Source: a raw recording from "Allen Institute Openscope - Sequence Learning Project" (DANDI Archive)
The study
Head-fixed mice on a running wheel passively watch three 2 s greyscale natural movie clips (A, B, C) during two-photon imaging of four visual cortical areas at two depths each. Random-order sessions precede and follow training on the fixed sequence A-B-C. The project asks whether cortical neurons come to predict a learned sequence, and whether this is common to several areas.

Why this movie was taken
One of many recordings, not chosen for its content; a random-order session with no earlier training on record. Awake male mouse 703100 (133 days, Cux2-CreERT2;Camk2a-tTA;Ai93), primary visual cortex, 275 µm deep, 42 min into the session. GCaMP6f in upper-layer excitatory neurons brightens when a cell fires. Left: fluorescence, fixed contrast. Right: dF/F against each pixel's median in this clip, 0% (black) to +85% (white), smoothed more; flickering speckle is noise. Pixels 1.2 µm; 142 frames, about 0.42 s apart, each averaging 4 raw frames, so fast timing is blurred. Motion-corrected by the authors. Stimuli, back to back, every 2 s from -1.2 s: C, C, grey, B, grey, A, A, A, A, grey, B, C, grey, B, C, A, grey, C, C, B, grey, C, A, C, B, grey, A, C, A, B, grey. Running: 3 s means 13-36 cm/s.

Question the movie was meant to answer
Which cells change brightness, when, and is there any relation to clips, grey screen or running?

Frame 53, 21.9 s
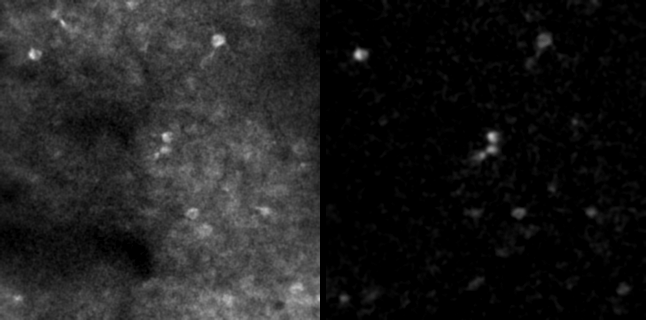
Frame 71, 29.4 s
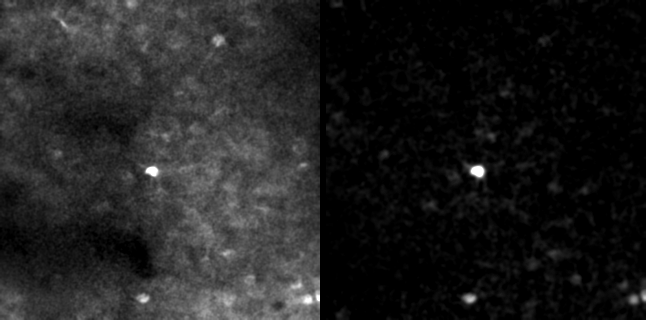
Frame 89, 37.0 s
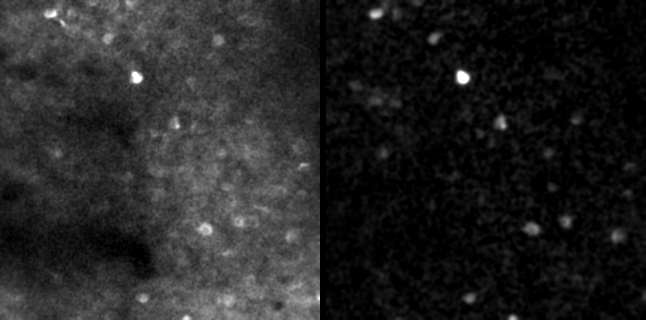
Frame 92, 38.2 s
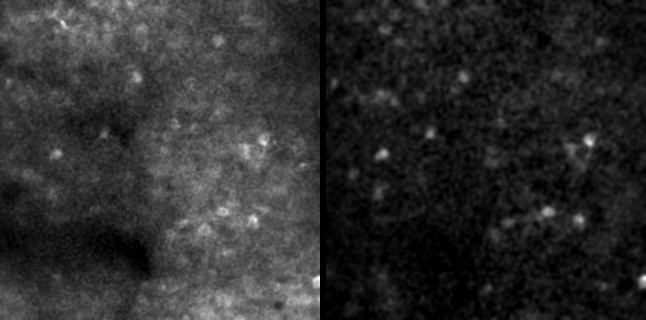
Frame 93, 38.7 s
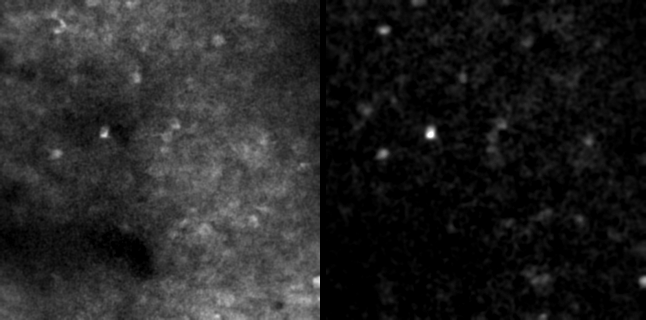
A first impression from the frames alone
The cell thought to fire early in C after B may be responding to the end of B or to the B-to-C join. Seen: the soma is already intensely bright at 26.9 s, about 0.1 s into C, and the group is active 0.2 s into the earlier B-to-C transition. A faint string of signal at about the same place appears at 38.7 s, as B ends before grey. Established: visual latency plus GCaMP6f rise leaves little time for C itself to cause a strong signal by 0.1 s, although each frame averages about 0.4 s. Inference: firing may start in the last frames of B and be strengthened by the change to C. It is strong in both B-to-C transitions and not in six other C's, so a dependence on the join is still possible in a mouse with no sequence training.

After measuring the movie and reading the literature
One visual neuron fired just before a clip change
One neuron in a mouse's visual cortex fired strongly around both switches from clip B to clip C, beginning before clip C on one of the two, but three days later it fired strongly around only 1 of 10 such switches, so neither a response to the switch nor a preference for the end of B is established.

The first reader suspected that a cell bright 0.1 s into clip C had begun to fire at the end of B, or responded to the B-to-C join. The brightening is real in one soma: 1.03 dF/F at 26.90 s and 0.89 at 21.43 s, the movie's two B-to-C joins, against an SD of 0.036. Motion, repeated frames and ROI choice do not produce it.

Frame 64, labelled 0.32 s before C, is already at 0.26. It ends at latest about 0.1 s into C. After grey, cells in this field show increased onsets only from about +0.3 s, and V1 latency to movie frames is about 74 ms (PMC10619982). Firing therefore very probably began during B on this join. On the other it did not: the frame at -0.21 s is flat. So the early start is seen on 1 of 2 joins. Averaging four raw frames, with an unstated label convention, blurs the onset but hardly creates frame 64.

That the end of B drives the cell is not established. Three of six B ends show some rise, two strong and one weak, and the weak one may run into grey. Compared with time shifts of its own trace, late-B activity is not above chance here (p = 0.19) or later (p = 0.13).

Dependence on the join is weaker still. The same cell, re-found three days later in rec_16015636 (local r 0.85), fired strongly around 1 of 10 joins, with a rise labelled 0.57 s before it, weakly late in one other B, and was near-silent at 8. Its largest event was 1.33 s into C. Training and adaptation intervened, so this does not refute the idea for the earlier day. In three other-mouse movies no cell was active at every B-to-C join.

Selection matters. This cell ranks first of 145 ROIs for activity at the two joins (p = 0.007), but 3 ROIs reach p <= 0.02 where 2.9 are expected. On the other side, same-type pairs of events are commoner in the field than under shuffling (7 of 26 cells, 1.4 expected), so clip-locked firing exists, and activity just after C onset exceeds shifts in this movie, though not later.

I conclude that the early onset is shown once, its cause is untested, and the cell fits the sparse, stochastic V1 movie episodes already described (PMC8397750). Spontaneous firing remains a serious rival. No source paper was found. Unaveraged frames from the full session, with many joins of each kind, would decide.

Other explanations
1. Spontaneous or state-related firing that happened to fall there, about 25%. For: late-B shift tests negative; U is the most extreme of 145 ROIs for this join (p = 0.007), but ROIs at p <= 0.02 number 3 against 2.9 expected, so the field shows no excess. Some ROI is active at both of a random pair of joins in 16% of pairs. Against: 7 of 26 two-event cells have same-type joins against 1.4 expected by label shuffling, so clip-locked firing does exist in the field.
2. Response to early C itself, about 14%. For: trial 1; activity at C 0 to +0.6 s exceeds shifts in the main movie (0 of 140 shifts as high). Against: trial 2 starts before C; 0 of 6 other Cs; not repeated later (p = 0.31).
3. Dependence on the B-to-C join, about 8%. For: 2 of 2 joins strong, 0 of 4 B-to-grey ends strong (Fisher about 0.07, one chosen cell). Against: onset before the join in 1 of 2; 1 of 10 later, beginning before the join. Training and adaptation intervene, so not excluded.
4. Motion, bleed or processing, about 3%. Not for the strong events. Averaging could blur the onset by up to one frame.
5. Running: 3 s means at the joins are 25, 20 and 25 cm/s, within the clip's range; not tested finely.

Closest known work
Nearest: PMC8397750 (opened at passages). V1 two-photon imaging of repeated natural movies: sparse spiking episodes, precise in time, stochastic across trials, rates unstable over weeks. Same: sparse and unreliable firing that changes between sessions. Different: one repeated movie, no random clip order or joins. Left as new: only that one cell's event began before a clip change on 1 of 2 joins, which is no new principle.
PMC10619982 (opened at passages): V1 movie-fields, latency about 74 ms; electrophysiology, 30 s movie.
PMC10849505 (opened at passages): V1 L2/3 grating sequences; after training more cells peak at onsets or just before the next transition. Different: this mouse had no sequence training on record at the main movie.
PMC12803279 (opened at passages): rapid effects of global context in V1, oddball sequences.
PMC8397766 (abstract only): drift of V1 responses to natural movies.

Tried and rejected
- Late-B preference: shift tests p = 0.19 and 0.13, not established.
- Field-wide excess of join-locked cells: 3 ROIs against 2.9 expected.
- B-to-C population effect: 8.5 events per join over 2 joins, but A-to-A has 8.3 over 3.
- A late-B class: 1 ROI by the strict onset rule had onsets in two or more late Bs; U did not pass that rule, its 38.7 s rise being too small.
- The group as one unit: rejected.
- rec_16015616 as the same field: no match (r about 0.1); rec_16015636 matches (0.72 overall, 0.85 locally).
- Exact onset: limited by 0.42 s averaging and unknown label convention.

